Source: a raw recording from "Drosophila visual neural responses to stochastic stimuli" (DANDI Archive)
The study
The authors alter ion channel expression in single cell types of the fly's motion-detection circuit, image neurons by two-photon microscopy during visual stimulation, and ask how input timing relates to the speed tuning of motion detection.

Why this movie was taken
It is one of many recordings, from manipulated and control flies, collected to measure visual responses of individual cell types. It was not chosen for what it shows and may be uneventful. A living female fly overexpresses the potassium channel slowpoke in Tm3, a medulla neuron that excites the T4 motion detectors. Tm3 neurons in the optic lobe express GCaMP6f (grey, brighter when calcium rises; excitation 930 nm). One panel. The clip runs 0 to 59.69 s in 195 frames, from raw frames 8689-9468 of 11577, 4 averaged per frame (about 0.31 s each), so faster changes are blurred. Times assume 13 Hz; the series header says 3 Hz, taken to be an error. Stored frames appear already motion-corrected, which can leave black margins and jumps; no bleaching correction; 1 px smoothing, fixed contrast, gamma 0.9, enlarged 2x. Stripes or uniform flicker are probably stray stimulus light. Scale, orientation and what was shown when are not known.

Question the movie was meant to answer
Does calcium in Tm3 neurons of this genotype change over time during a visual-stimulus session, and if so where and with what time course?

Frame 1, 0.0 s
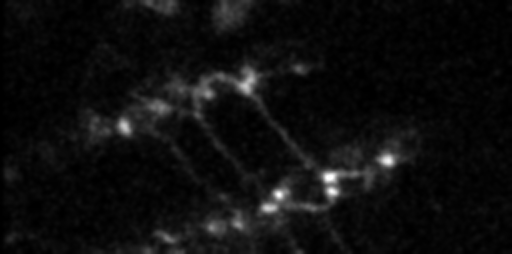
Tm3 neurons carry brightness-increment (ON) signals down through the medulla, and here a few columns of them link two tiers of arbors by thin, roughly parallel neurites. From known anatomy, Tm3 arborizes in outer layers M1 and M4/5, again in M9/10, and sends an axon on to the lobula. The upper tier is therefore probably M4/5 and the lower one M9/10, since fine processes continue beyond it, but orientation is unknown. The soft patches above could be M1 arbors or cell bodies.

In other work, L1 releases less glutamate when light increases, which relieves inhibition of Tm3. Tm3 depolarizes, calcium enters, and its terminals release acetylcholine onto T4 dendrites in M10. Slowpoke is a calcium-activated, voltage-gated potassium channel. Extra copies should speed repolarization and perhaps shorten Tm3's response, so the study asks whether that shifts T4's speed tuning.

GCaMP6f is now brightest in compact swellings of the lower tier, probably boutons, while the connecting neurites are dim. Thicker varicosities simply hold more indicator, so this pattern need not mean higher calcium there. One frame cannot separate rest from response; the test is whether these swellings brighten, and whether columns do so together or in turn.

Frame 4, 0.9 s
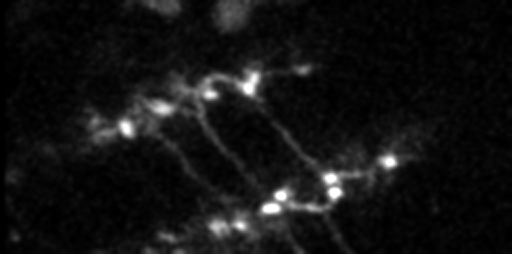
Tm3 calcium probably rose across several columns at once. GCaMP6f brightens within 0.3 s in the swellings of both tiers, by roughly 20 to 60%, and the upper tier gains proportionally as much as the lower boutons. It eases in most swellings by 0.6 s and is at or near its highest in both tiers at 0.9 s. A shared depolarization would do this: a light increment seen by neighbouring columns would open voltage-gated calcium channels in both arbor tiers of each cell. The connecting neurites brighten too, two of them by more than half, so the rise is probably not confined to varicosities.

The rise is not proven to be neural. The easing at 0.6 s coincides with a faint process and spot appearing briefly at the far edge of the field, so the brain probably moved a little through the focal plane then. The soft patches above also brighten, by about a fifth to a third, through focus or calcium of their own. A later fall in the arbors with these patches unchanged would favour calcium. The order of the tiers cannot be read as signal travel, because conduction along a Tm3 cell takes milliseconds.

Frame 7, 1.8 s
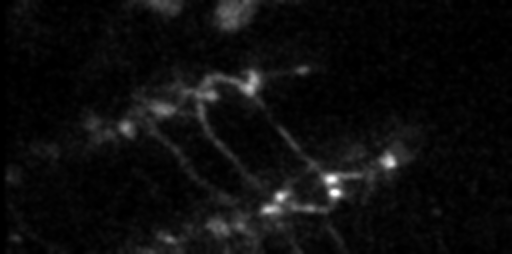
Tm3 calcium is falling back across several columns, which supports the earlier reading that the rise was neural. GCaMP6f dims stepwise from 0.9 to 1.8 s, by about 40 to 60% in the upper swellings but only about a quarter in the paired lower boutons and their outer neighbour. The long neurite loses only about a tenth, though its neighbours lose somewhat more, and the larger soft patch above does not dim. A general focus or brightness shift should have dimmed all of these alike, though slight movement may still contribute.

The columns do not fall identically. The outermost upper swelling stays bright at 1.2 s before dropping, while the dimmer lower boutons beyond the inner ones, toward the opposite end, fade early and lose more than half. The paired boutons and their outer neighbour stay brightest, perhaps from longer calcium elevation or more indicator; display saturation at 0.9 s could also hide part of their fall.

As Tm3 repolarizes, its calcium channels probably close, and pumps and buffers clear the remaining calcium. Slowpoke could hasten repolarization, but this fall also includes clearance and GCaMP6f unbinding, so its speed cannot be credited to slowpoke without controls.

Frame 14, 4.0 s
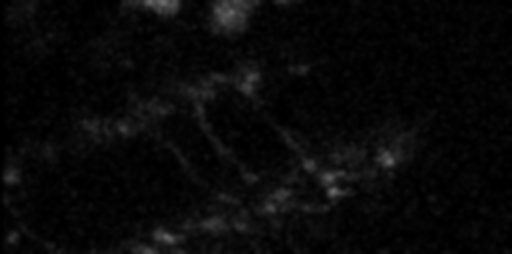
Tm3 calcium drops well below its 1.8 s level, so that earlier fall was only a partial dip in a longer elevation. GCaMP6f recovers slightly in both tiers at 2.2 s and stays fairly high at 2.5 s. By 3.1 s the paired lower boutons and their outer neighbour have dimmed, while the inner lower boutons hold longer, the brighter one until about 3.4 s. Both tiers then collapse by 3.7 s while the connecting neurites stay visible, which favours a calcium fall over lost focus.

The further dimming to 4.0 s is less secure: the neurites fade too, and a spot at the far edge of the field brightens from 3.7 s, so tissue movement probably contributes. The larger soft patch above is brightest at 3.7 s and only then begins to dim, so any calcium change there lags the arbors.

A darkening stimulus could explain the collapse: L1 would release more glutamate, inhibit Tm3 and close its calcium channels. The staggered fall might reflect columns viewing different points in space, but the stimulus timing is unknown.

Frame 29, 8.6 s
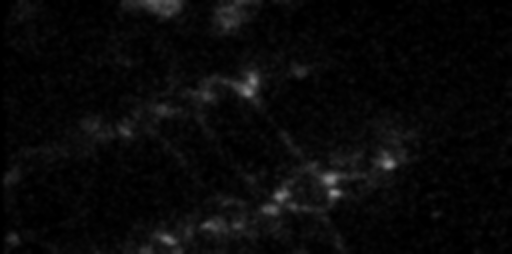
Tm3 calcium stays low for about four seconds, then rises again in both tiers. GCaMP6f in the paired lower boutons dims further by 4.9 s and only flickers, most clearly at 7.7 s, so the earlier collapse led into a sustained low state. By 8.6 s the outer upper swelling, the paired and inner lower boutons and their outer neighbour have roughly doubled from their 8.3 s level. The connecting neurites gain much less and the soft patches above hardly gain, which argues for calcium entry over a general brightness change.

The larger soft patch behaves unlike the arbors: it loses nearly half its signal in a smooth decline across the quiet period, while its neighbour holds steady. A focus shift should have changed both. A cell body slowly clearing calcium would do this, because it has much volume for its membrane.

A renewed light increment could explain the rise: less glutamate from L1 would let Tm3 depolarize and reopen its calcium channels. Stimulus timing is unknown, so a repeat is only a guess.

The lower boutons at the opposite end change little through either state, so they may belong to cells that were not driven.

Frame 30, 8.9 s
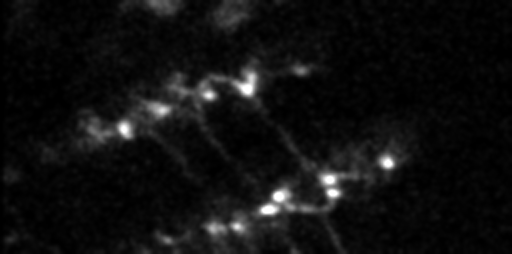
Tm3 calcium surges now, confirming that the gain at 8.6 s was the start of a real rise. Within 0.3 s GCaMP6f brightens two- to sixfold in swellings of both tiers across the responding columns, including upper arbors that were barely visible at 8.6 s. A shared ON depolarization opening calcium channels throughout each cell would fit, and 0.3 s is long enough for GCaMP6f to report it. Several boutons reach display saturation, so their true peak is hidden.

The connecting neurites roughly double and the thin processes leaving the lower tier, probably lobula-bound axons, gain two- to threefold, so calcium probably rises there too, as expected if the whole cell depolarizes. The larger soft patch also begins to brighten, by about 40%, which suits a cell body sharing the response.

Focus is a poor explanation. The opposite-end boutons, the spots at the far edge and the smaller patch show no change beyond their usual fluctuation, although a shift of plane should have altered them as well.

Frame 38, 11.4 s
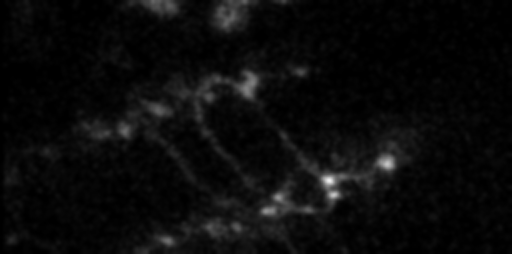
Tm3 calcium falls after staying at its peak until about 9.2 s, but the columns do not fall together. By 9.8 s GCaMP6f has lost 40 to 55% in the upper arbors toward the opposite end, in one inner lower bouton and in the dim lower boutons beyond it. The paired boutons have lost only a tenth or so, and their outer neighbour holds until 10.8 s before dimming. The inner bouton beside the pair dims more gradually. This reverses the pair-first order near 3 s, so it may reflect a stimulus crossing columns in another order, but it is not a fixed property of the cells.

The long neurite meanwhile rises to 9.5 s, after the boutons have begun to fall, and is still near its 8.9 s level at 11.4 s. Calcium in the shaft therefore seems to change later than in the small boutons, where channels probably close and extrusion acts fastest. The probable lobula axon of the pair's column instead loses most of its signal.

The larger soft patch keeps brightening through the whole fall. It now looks ring-like, as a cell body with a GCaMP-poor nucleus would, favouring a soma over M1 arbors, with calcium that integrates slowly.

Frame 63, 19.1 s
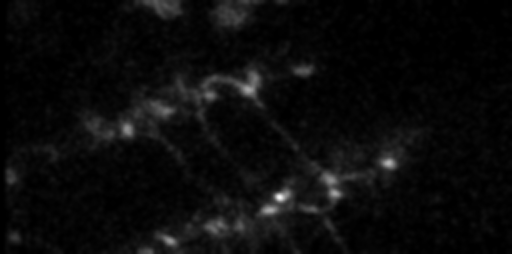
Tm3 calcium seems to be alternating between sustained high and low states. GCaMP6f reaches a minimum near 12.0 s and rebounds by 12.6 s, most clearly in the inner lower boutons and one of the pair, so the 11.4 s fall led into a dip within a longer elevation, like that at 1.8 s. A far-edge spot appears briefly at 12.0 s, so movement deepens part of this dip. Both tiers dim by 13.8 s while the middle neurite stays clear, and they are near their low by about 14.5 s. An inner lower bouton leads at 18.5 s, and both tiers surge at 18.8 s. The weaker signal at 19.1 s coincides with the far-edge process coming into view, so focus probably exaggerates that drop.

The falls near 3.5 and 13.5 s and the rises near 8.7 and 18.6 s are each about 10 s apart. Alternating light and dark of roughly 5 s each could impose this rhythm by lowering and raising L1 glutamate, but this is a guess.

The larger soma again fades slowly, by more than half from 13.8 to 18.5 s, and rises with the surge, while the smaller soma and opposite-end boutons stay steady. That argues against a global brightness change. Neurites and lobula axons fade and return with the arbors, so their calcium probably changes too.

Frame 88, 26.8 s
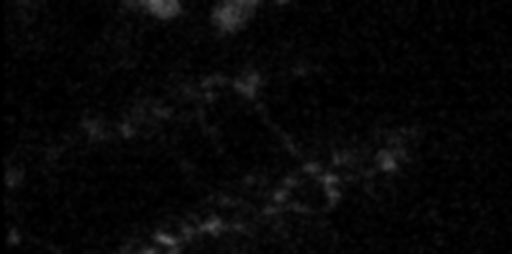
Tm3 calcium completes another high-to-low cycle, which strengthens the case for a rhythm of about 10 s. GCaMP6f peaks in both tiers at 19.4 to 19.7 s, fluctuates, and is high again at 22.5 s. At 22.8 s the inner lower boutons are still bright while the paired boutons' outer neighbour and the outer upper swelling have begun to dim. All collapse by 24.3 s, about 10 s after the previous fall. Alternating light and dark could drive this through L1, but stimulus timing is unknown.

The neurites brighten with the arbors, so calcium probably rises there too. At 24.3 s they keep about half their earlier signal while most boutons have lost three quarters or more, as expected if small varicosities clear calcium faster than the shafts. By 26.8 s the neurites have faded as well.

The larger soma rises slowly through the high phase, is brightest from about 22 to 24 s, and then declines to 26.8 s, trailing the arbors at both ends. The smaller soma and the opposite-end boutons show no consistent change, so a shift of focus or brightness does not explain the cycle. The dip near 21.2 s, when the far-edge spot reappears, probably includes movement.

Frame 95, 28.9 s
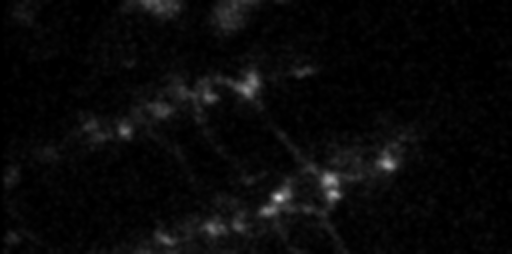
Tm3 calcium rises again almost on cue, about 10 s after the rises near 8.7 and 18.6 s, so a regular external drive such as alternating light and dark now looks more likely than spontaneous fluctuation. GCaMP6f stays low with only flicker until 28.3 s. The inner lower boutons begin to gain by 28.6 s, and by 28.9 s swellings in both tiers brighten across columns, probably as relief from L1 inhibition lets Tm3 depolarize and open its calcium channels.

Focus alone is a poor explanation: at 27.4 s the long neurite joining the tiers was about as clear as it is now, yet its boutons were much dimmer. For this column, at least, the low state is therefore mostly low calcium.

The probable lobula axons also nearly double at 28.9 s, so calcium probably rises along the whole cell. The larger soma falls to its minimum at 28.6 s and only then turns upward, late as before, while the smaller soma and the opposite-end boutons stay within their usual fluctuation.

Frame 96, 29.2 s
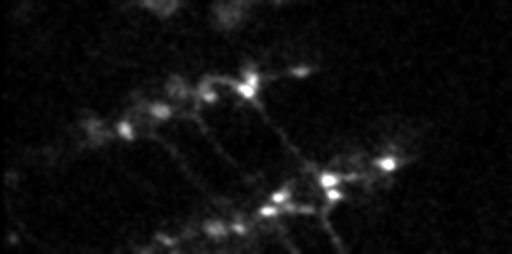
Tm3 calcium continues to rise steeply in both tiers, so the increase that began near 28.6 s now looks like a full ON-type response rather than flicker. Within 0.3 s GCaMP6f more than doubles in the outer upper swellings and about doubles in the paired lower boutons and their outer neighbour, while the middle of the neurite joining these tiers gains only about a third. That favours calcium entering the boutons first, probably through voltage-gated channels as Tm3 stays depolarized, and T4 would then receive more acetylcholine. A probable lobula axon also doubles, so the depolarization probably reaches it.

The inner lower bouton that was already bright gains less than the pair, which may mean the columns are driven at slightly different times. Display saturation could hide part of its gain, though.

This jump comes about 20 s after the similar one at 8.9 s, or two of the proposed cycles, which fits a regular drive. The larger soma gains about a fifth, far less than the boutons, again as a slow integrator would.

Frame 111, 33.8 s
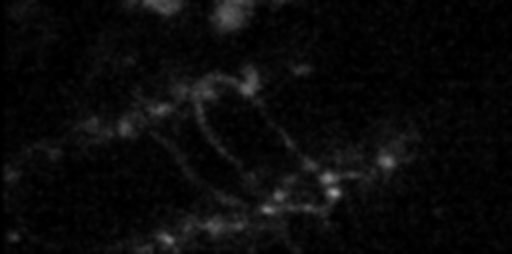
Tm3 calcium peaks at 29.5 s, stays high for nearly five seconds, then collapses about 10 s after the previous fall, which strengthens the case for a regular external drive. GCaMP6f drops by about a third from the peak by 30.2 s, continues slightly lower to 31.7 s and recovers at 32.3 s, much as in earlier high phases. The long neurite peaks slightly later than the boutons and keeps most of its signal through the dip, which favours a calcium change in the swellings over lost focus.

By 33.2 s the paired boutons' outer neighbour and one inner bouton have dimmed while the lower of the pair stays bright, so no fixed order of columns holds. By 33.8 s both tiers are low. The middle neurite remains traceable and the larger soma is still bright after rising through the plateau, favouring repolarization, channel closure and calcium extrusion in the arbors, with slower clearance elsewhere.

In other work Tm3 responds transiently to light flashes of 5 s (PMC6845231). A plateau that dips and recovers could therefore reflect repeated increments, from flicker or moving patterns, as readily as steady light.

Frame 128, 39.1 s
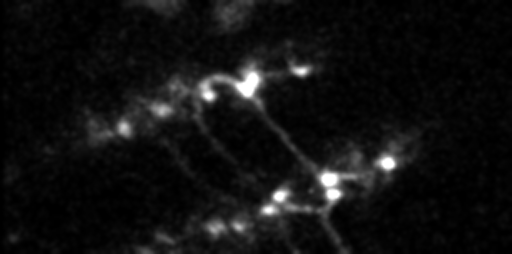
Tm3 calcium completes another low phase and surges again about 10 s after the rise near 28.9 s. A regular external drive, perhaps alternating dark with light or flicker, remains the best guess. GCaMP6f loses most of its remaining bouton signal by 34.8 s, then drifts slightly lower through 38.2 s, as expected if Tm3's calcium channels stay closed while extrusion finishes clearing calcium. Both tiers then brighten together by 39.1 s, so the rise takes under a second, probably as relief from L1 glutamate depolarizes neighbouring columns.

The long neurite and its probable lobula axon now brighten about fourfold too, which suggests calcium entry throughout the cell. The smaller soma is unusually dim at 39.1 s, so a slight movement may colour this frame. Focus is unlikely to explain everything: the middle neurite is no brighter than at 33.8 s, yet the upper swelling beside it is more than four times brighter. The larger soma fades smoothly through the low phase, to a little over half its 33.8 s level, and turns upward with the surge. The slow decline therefore reads as calcium clearance in a cell body rather than drift.

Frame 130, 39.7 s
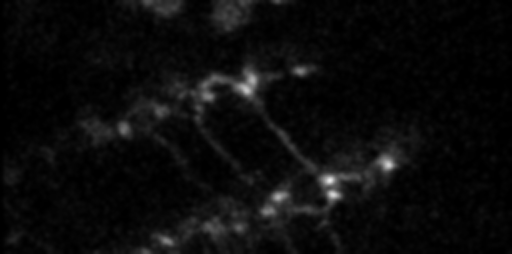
Tm3 calcium falls quickly from its 39.1 s peak, so this surge is brief at its height, though both tiers remain well above the preceding low state. GCaMP6f dims stepwise at 39.4 and 39.7 s, losing about 40 to 55% in the upper swellings, the paired and inner lower boutons and their outer neighbour. The neurite joining the tiers peaks at 39.4 s and is unchanged overall, and the one beside it hardly changes, favouring a calcium fall in the boutons. A transient ON response would fit: depolarization sags, calcium channels close and extrusion catches up. Slowpoke could speed this repolarization, but nothing here isolates its effect. Earlier high phases also dipped and recovered, so this need not be the end of the plateau.

The probable lobula axon nearly halves along with the boutons, so it may carry the same transient. The smaller soma and an opposite-end bouton, both dim at 39.1 s, return to their usual level, so a slight movement may add to the change. It should not leave the neurites steady while the swellings around them halve, however.

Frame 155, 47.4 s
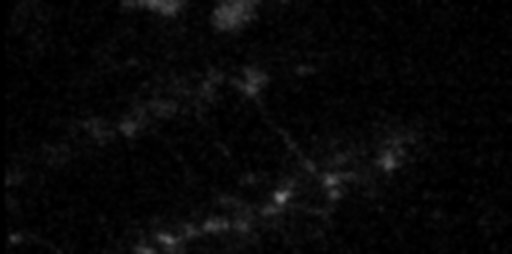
Tm3 calcium rebounds from 40.0 s, so the fall at 39.7 s was a dip within the plateau, and it then collapses about 10 s after the previous fall. This fits a periodic drive, perhaps repeated light increments followed by darkness that restores L1 inhibition. GCaMP6f is high in both tiers at 40.0 and 40.9 s and again at 42.8 s, and the neurites stay bright, so calcium is probably raised throughout the cells.

At 41.8 to 42.2 s one inner lower bouton and the upper arbors toward the opposite end have lost more than half their signal, while the paired boutons and their outer neighbour stay bright; the dimmed arbors partly recover by 42.8 s. Columns may be driven at different times, but local movement could contribute. At 43.7 s the boutons have dimmed while the long neurite stays fairly clear, favouring channel closure and calcium extrusion. The brighter inner bouton lags the others, at about half its peak when the pair has fallen to about a quarter at 44.3 s. By 44.9 s the neurites fade too, as slower clearance would predict. The low state persists to 47.4 s, with the larger soma declining gradually and the smaller one steady.

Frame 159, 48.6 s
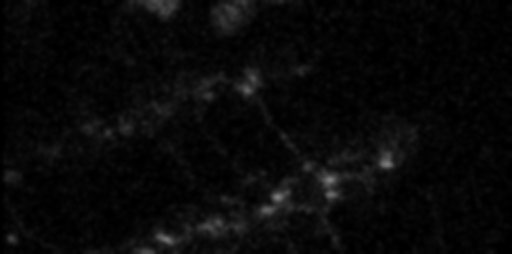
Tm3 calcium probably begins another rise at 48.6 s, about 10 s after the surge near 39 s, so the regular external drive appears to continue. GCaMP6f stays low until 48.3 s, then within 0.3 s brightens in the paired lower boutons, their outer neighbour and, more modestly, the upper swelling of the same column. Renewed light that lowers L1 glutamate and lets Tm3 depolarize would explain this, but the gain is still smaller than the earlier surges and rests on one frame.

The inner lower boutons do not lead this time: the brighter one dims from 47.7 to 48.3 s and only regains about its earlier level, while its neighbour gains more clearly. This weakens the idea of a fixed order among columns.

The long neurite and especially its probable lobula axon brighten at the same moment, as they did with earlier rises, so calcium probably enters along this column's whole length. The larger soma, which looks more ring-like, has reached the bottom of its slow decline and does not brighten yet. With the smaller soma also steady, this argues against a global brightness change.

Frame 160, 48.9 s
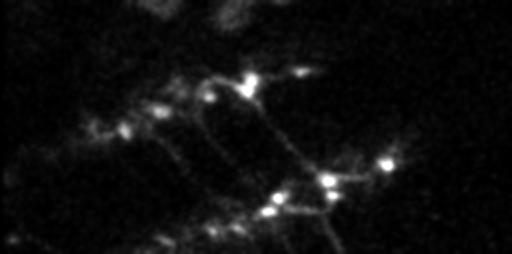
Tm3 calcium surges in both tiers, confirming that the weak gain at 48.6 s was the start of a real rise, again about 10 s after the previous one. Within 0.3 s GCaMP6f climbs to display saturation in parts of the outer upper swelling, the paired and inner lower boutons and their outer neighbour, and upper arbors of other columns emerge too. The middle of the long neurite gains about 60% while the swellings at its ends gain roughly three- to fivefold, which favours strong calcium entry at the swellings over focus alone. Renewed light relieving L1 inhibition would explain it. The upper tier's catch-up after the lower boutons is too slow to be conduction.

Neighbouring neurites and the lobula axons also gain two- to threefold, as calcium rising through the whole cell would produce. The larger soma brightens by about 40% from its minimum, joining the response, while the smaller soma and opposite-end boutons stay within their usual fluctuation. As near 8.9 and 28.9 s, then, nothing shows the plane shifting in step with the surge.

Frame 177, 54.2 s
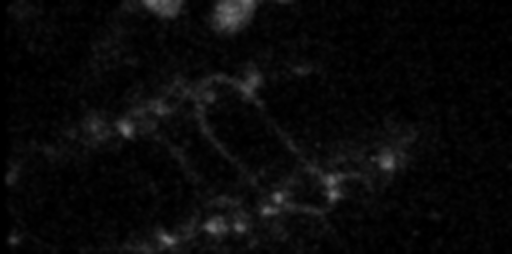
Tm3 calcium stays elevated for about five seconds but fluctuates throughout, then collapses by 54.2 s, roughly 10 s after the previous fall. GCaMP6f in both tiers dips at 49.5 s, peaks again at 51.7 s, dips at 52.3 s and partly recovers by 52.9 to 53.2 s. Repeated rises within one plateau fit several light increments, as from flicker or moving patterns, better than one steady step, with calcium channels reopening each time Tm3 depolarizes. Slowpoke might help the cells repolarize between increments, but this movie cannot show that.

Focus may shape some of these dips: far-edge structures come faintly into view at 49.2 to 49.5 s, and the long neurite weakens at 52.3 s along with the boutons. Recovery is also uneven. The paired boutons and their outer neighbour are back near their 48.9 s brightness at 52.9 s, while the inner boutons and the upper arbors toward the opposite end recover later.

At 54.2 s the middle neurite remains clear while most boutons are dim, favouring channel closure and calcium extrusion. The larger soma has risen by about two thirds during the plateau, jumping at about 51.4 s, and is still bright after the arbors collapse, so its calcium again outlasts theirs.

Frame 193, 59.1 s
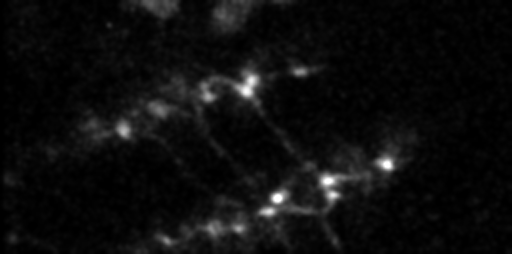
Tm3 calcium settles into another low phase and then surges by 59.1 s, the sixth rise at roughly 10 s spacing, so a regular external drive remains the best explanation. GCaMP6f finishes dimming in both tiers by about 55.1 s and only flickers through 58.2 s, most clearly at 55.4 s, as expected if L1 inhibition keeps calcium channels closed and extrusion holds calcium down. Renewed light would then depolarize the columns together, and both tiers brighten within 0.9 s, with an inner lower bouton leading at 58.5 s.

The middle neurite offers a useful check: it was at least as clear at 54.2 s as now, yet the inner lower boutons are now about three times brighter, which favours calcium entry over focus. The neurite and a probable lobula axon faded during the low phase and return with the surge, so their calcium probably cycles as well. The larger soma declines by half over about four seconds and then turns upward, while the smaller soma changes little.

Some boutons again reach display saturation, so extra slowpoke does not abolish these responses, although this peak is the smallest of the surges. Whether slowpoke alters their timing requires control flies.

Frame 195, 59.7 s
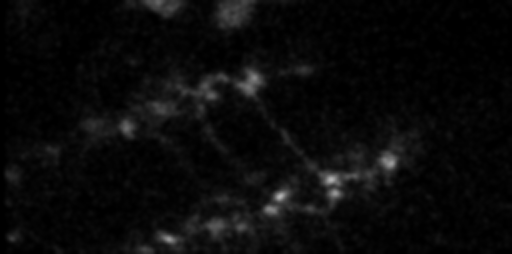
Tm3 calcium drops back within 0.6 s of its surge, although most boutons remain above the preceding low state. GCaMP6f dims first in the outer upper swellings, while the paired and inner lower boutons hold until 59.4 s and the upper arbors toward the opposite end hold or gain slightly. By 59.7 s both tiers are much dimmer, yet the middle of the long neurite is unchanged from 59.1 s, which favours lower calcium in the swellings over focus alone. A transient ON response would do this: depolarization sags, calcium channels close and extrusion takes over. Slowpoke could contribute, but this genotype alone cannot show it.

The probable lobula axon loses more than half its signal with the arbors, as it did after the 39.1 s peak, so it may share the transient. The opposite-end boutons brighten at 59.7 s, so a small movement may add to the fall, but both somata are steady. Earlier plateaus dipped soon after onset and recovered, so this may be another such dip, but the clip ends here.

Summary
Tm3 neurons carry brightness-increment signals through the medulla to T4. In other work, light reduces glutamate release from L1, Tm3 depolarizes, calcium enters, and its terminals release acetylcholine; this ON response also depends on GABA receptors and is spread over several synapses (PMC6845231). Here, swellings in two arbor tiers, probably M4/5 and M9/10, alternated between high and low GCaMP6f signal across several columns. Calcium was high from the start until about 3.4 s, then rose near 8.7, 18.6, 28.9, 38.6, 48.7 and 58.7 s and fell near 13.5, 23.7, 33.7, 43.6 and 53.9 s. Each state lasted about 5 s. A programmed stimulus probably drove this, alternating darkness or a still scene with light, flicker or motion, but no stimulus record was available. The connecting neurites and probable lobula axons followed the same cycle, and one probable soma followed it slowly. A second soma, the opposite-end boutons and far-edge spots did not, which argues against focus or global brightness as the cause. High phases were uneven, often dipping and recovering, and the last rise, the smallest, had partly fallen by 59.7 s. Slowpoke should hasten repolarization, but its effect cannot be isolated here.

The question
Yes. Tm3 calcium changes over time in a cycle of about 10 s. Signal in most swellings is about 2.5 to 5 times higher in high than in low states, and in neurites and probable axons about 2.5 to 3 times. Rises take about 0.3 to 1 s; falls take roughly 1 to 2 s. The high frames at 8.9 and 29.2 s against the low frame at 47.4 s show the contrast. From 48.6 to 48.9 s the long neurite's middle gained about 60% while the swellings at its ends gained three- to fivefold. Peak sizes remain uncertain because of display saturation and averaging, and the order of columns varied between cycles. Other flies in the dataset, including a control and slowpoke-knockdown flies, show a cycle of about 10 s, and two knockdown clips taken from the same point of the session cycle in phase. The rhythm therefore most likely belongs to the stimulus, not to slowpoke. Any effect of slowpoke on timing needs stimulus times and matched controls.

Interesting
First, the larger probable soma responds, but slowly. It roughly doubles over each high phase, is brightest as the arbors collapse, and decays across the low phase, as if it smoothed the arbor signal over about 2 s. A large cytoplasm with little membrane for its volume could do this. I am confident of the time course, less so that it belongs to a column in view. Volumetric imaging of single labelled Tm3 cells would test it.

Second, calcium fluctuates within high phases, with dips such as those near 1.8, 39.7 and 52.3 s followed by recovery. Tm3 responds transiently to 5 s flashes in other work (PMC6845231), so renewed rises suggest repeated light increments. Confidence is moderate: at about 0.6, 12.0, 19.1, 21.2 and 49.5 s far-edge structures came into view, so brief movement probably deepened those dips. Aligning unaveraged frames to stimulus times would test this.

Third, the cell's compartments keep different time. Small boutons rise and fall first, the long and middle neurites trail by about 0.3 s, and the soma trails by more than a second. Geometry and extrusion could explain this without any difference in voltage. Voltage imaging would separate them.

